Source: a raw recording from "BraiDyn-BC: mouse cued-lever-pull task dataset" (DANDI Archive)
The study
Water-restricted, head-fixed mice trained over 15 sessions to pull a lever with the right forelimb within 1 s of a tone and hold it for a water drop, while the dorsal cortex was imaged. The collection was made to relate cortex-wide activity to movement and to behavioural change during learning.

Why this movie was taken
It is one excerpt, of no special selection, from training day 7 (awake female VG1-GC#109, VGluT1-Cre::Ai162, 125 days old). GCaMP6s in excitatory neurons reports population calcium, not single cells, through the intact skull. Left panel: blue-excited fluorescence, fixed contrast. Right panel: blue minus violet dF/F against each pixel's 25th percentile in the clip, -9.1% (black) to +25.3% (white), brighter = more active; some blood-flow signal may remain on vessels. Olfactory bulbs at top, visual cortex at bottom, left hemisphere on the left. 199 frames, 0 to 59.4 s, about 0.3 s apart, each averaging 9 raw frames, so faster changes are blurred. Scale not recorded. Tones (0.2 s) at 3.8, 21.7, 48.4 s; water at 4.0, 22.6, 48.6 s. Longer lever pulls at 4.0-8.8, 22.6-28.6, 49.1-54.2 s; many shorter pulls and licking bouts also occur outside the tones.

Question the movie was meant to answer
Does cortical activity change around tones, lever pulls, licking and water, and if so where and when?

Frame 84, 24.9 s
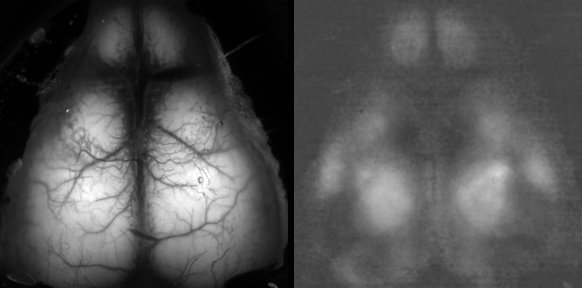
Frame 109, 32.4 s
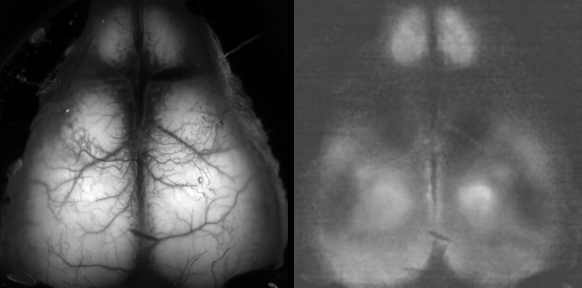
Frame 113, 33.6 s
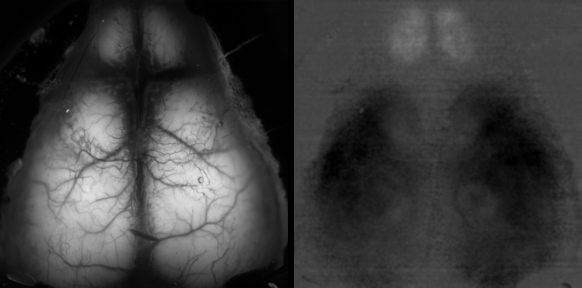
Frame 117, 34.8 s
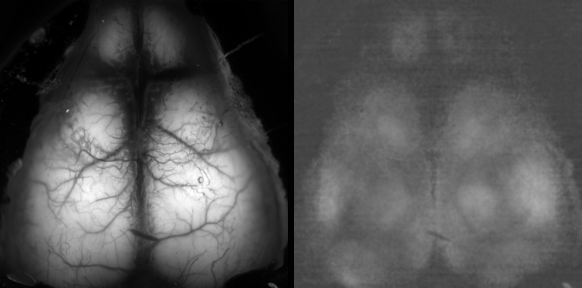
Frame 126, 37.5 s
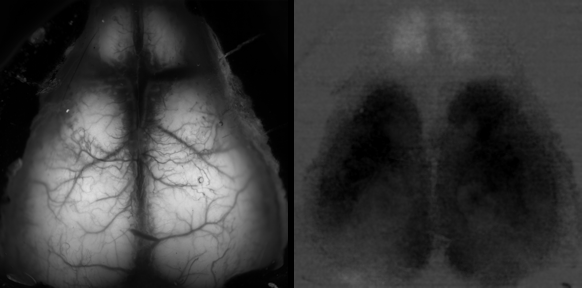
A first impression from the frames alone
One compact right-sided node goes dark on its own while its surround stays at or above baseline, and at other times is locally bright. Seen: at 21.9, 32.1 and 57.6 s a small spot at nearly the same place lies below a surround that is at baseline or active. At 6.6, 14.7, 24.9 and 25.2 s about the same place is brighter than its surround. It sits off the small ring-shaped mark nearby, and no equally clear isolated dark spot appears on the left. The dark moments fall just after the second tone and before the pull, just after an uncued bout ends, and during an uncued pull. Inference: excitatory cells for the limb not assigned to the lever may be locally suppressed around right-limb action, for example through callosal recruitment of inhibition. A local vessel with delayed dilation is the main rival. The notes describe the larger strip but not this isolated sign-changing spot.

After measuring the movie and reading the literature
One patch of cortex stays dim during lever-pulls
In one minute of one mouse's recording, a small patch of right-side cortex, possibly the area for the resting left paw, was dimmer than its neighbours at some point in 9 of 17 lever-pulls; it was not shut off below its resting level, and it did not do this in the mouse's other two recordings.

The evidence against a general rule comes first. In this clip the patch is dark in 9 of 17 pulls: none of the 7 before 21.6 s and 9 of the 10 after. In the same mouse, aligned by vessels, it is essentially absent on day 1 and day 11 at every threshold tried. No paw video, raw violet frames or limb map was available, so the cause is untested.

What is seen is nevertheless real. A lever pull comes with a broad rise in calcium signal over both hemispheres, and one compact patch in right parietal cortex often fails to rise as far as the tissue around it. Requiring it to be darker than all eight directions finds it in 37-43 of 199 frames against 1 at the mirror site; it is the commonest isolated dark site in this movie. Ten of 12 dark episodes touch a pull. The timing is unlikely by circular shift (p = 0.005; 0.017 in the later part alone), but licking fits equally well.

The description needs two corrections. It is not one spot that changes sign: the dark core is near (212,157) and the bright node about 15 pixels behind it. And it is not darkness below rest: the patch sits at a median of +3.2% with its ring at +6.3%, always above its own quiet level. This is missing recruitment, not silencing.

Could vessels or processing make it? The patch lies at or beside a vein junction, and sinus brightening accompanies it. But blue falls while reconstructed violet rises, which absorption would not do. Violet follows with a 0.3-0.6 s lag more strongly than at most of 303 other sites, and nearby vein points do not change with it. The subtraction supplies about a third of the depth, and the per-pixel baseline may add a little; motion is too small.

By position alone this may be forelimb somatosensory cortex for the left paw, which rests on a fixed support. Weak drive to that patch is the simplest account. Inhibition from the other hemisphere is not supported: the mirror site does not move in opposition (r = 0.35; 0.08 with global activity removed), and only 1 of 3 cued pulls shows a striking left-right contrast.

The nearest known result is weaker ipsilateral activation, without negative activation, in mice pressing with one forepaw; cats show reduced SI responses when the ipsilateral paw is touched. What remains is a small patch, in one clip, that comes and goes. Aligning spot-minus-ring to left-paw tracking and raw violet across sessions would decide.

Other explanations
1. Vessel absorption or delayed dilation (about 20%). FOR: the spot lies at or beside a vein junction; sinus lines brighten in dark frames (blue +1.49, violet +0.75 relative to other frames) and spot contrast correlates with the sinus artefact at r = -0.34. A transient vascular state starting at about 22 s would also explain absence on other days. AGAINST: blue falls while violet rises; blob rather than vessel shape; nearby vein points do not follow it.

2. Brain motion: rejected. Shift SD 0.012 and 0.007 px, correlation 0.10 and -0.18 with spot contrast; gradient up to 6%/px predicts under 0.1%.

3. Callosal or local inhibition tied to right-limb action (about 10%). FOR: at the pull at 22.6 s the mirror site reached 21% with the spot at about 7.7%. AGAINST: 1 of 3 cued pulls; spot-mirror contrast r = +0.35, +0.08 after removing global activity; level above rest. Excitatory calcium cannot separate less drive from inhibition.

4. Per-pixel baseline. The 25th-percentile baseline and clipping of rest at -9.1% (13 frames at the spot) could offset the spot by -0.7 to -0.8%, exaggerating but not creating the changing contrast. All 39 dark frames are unclipped.

5. Licking or posture rather than pulling: not separable, the overlap is the same.

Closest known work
NEAREST: PMC13485463 (opened, passages): mouse forepaw-press fMRI; bilateral sensorimotor activation, stronger contralaterally, no significant negative activation. Same: weaker ipsilateral recruitment in an active one-paw task. Differs: BOLD, group averages. LEFT AS NEW: only that, in one clip, the shortfall is a small patch that comes and goes between bouts.
PMC1087848 (opened, passages): anaesthetised cat, intrinsic imaging; ipsilateral forepaw flutter gives little SI response, and bilateral about 35% less than contralateral. Differs: species, passive touch.
PMC3400596 (opened, passages): anaesthetised rat voltage-dye imaging; ipsilateral paw responses weaker, later, with offset foci. Differs: passive.
PMC9671502 (opened, passages): mouse widefield, self-initiated lever pulls, limb cortex; no such spot in passages read.
PMC10097678 (opened, passages): locates forelimb S1 by widefield imaging and silencing; bears on anatomy only.
PMC12307678 (opened, passages): same dataset; no such spot described.

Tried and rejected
- Motion as source: rejected. Repeated frames: none.
- Single sign-changing node: rejected. Suppression below rest: not supported.
- Push-pull with the mirror site: not supported.
- Pull-specific rather than lick-specific: not separable.
- Repeat in same mouse on days 1 and 11 (registration correlation 0.95-0.96): not found at any threshold; viewed at higher gain.
- Clipping as source of the blue/violet result: excluded frames with clipping, result kept.
- First ROI at (211,166) mixed dark spot and bright node and gave only -0.59% at 32.1 s; recentred.
- The first circular-shift result (no match) used fewer shifts; the wider one gives p = 0.005, or 0.017 within the later part. The site was chosen because it looked dark, so these p values concern timing only.
- Could the processing produce it? Subtraction adds about a third of the depth but the spot is in blue alone; 9-frame averaging hides order within 0.3 s; the clip is one minute chosen without selection, and the site is stationary in neither half; per-pixel baseline may add -0.7 to -0.8%.
- Nine searches found no description of such a spot.

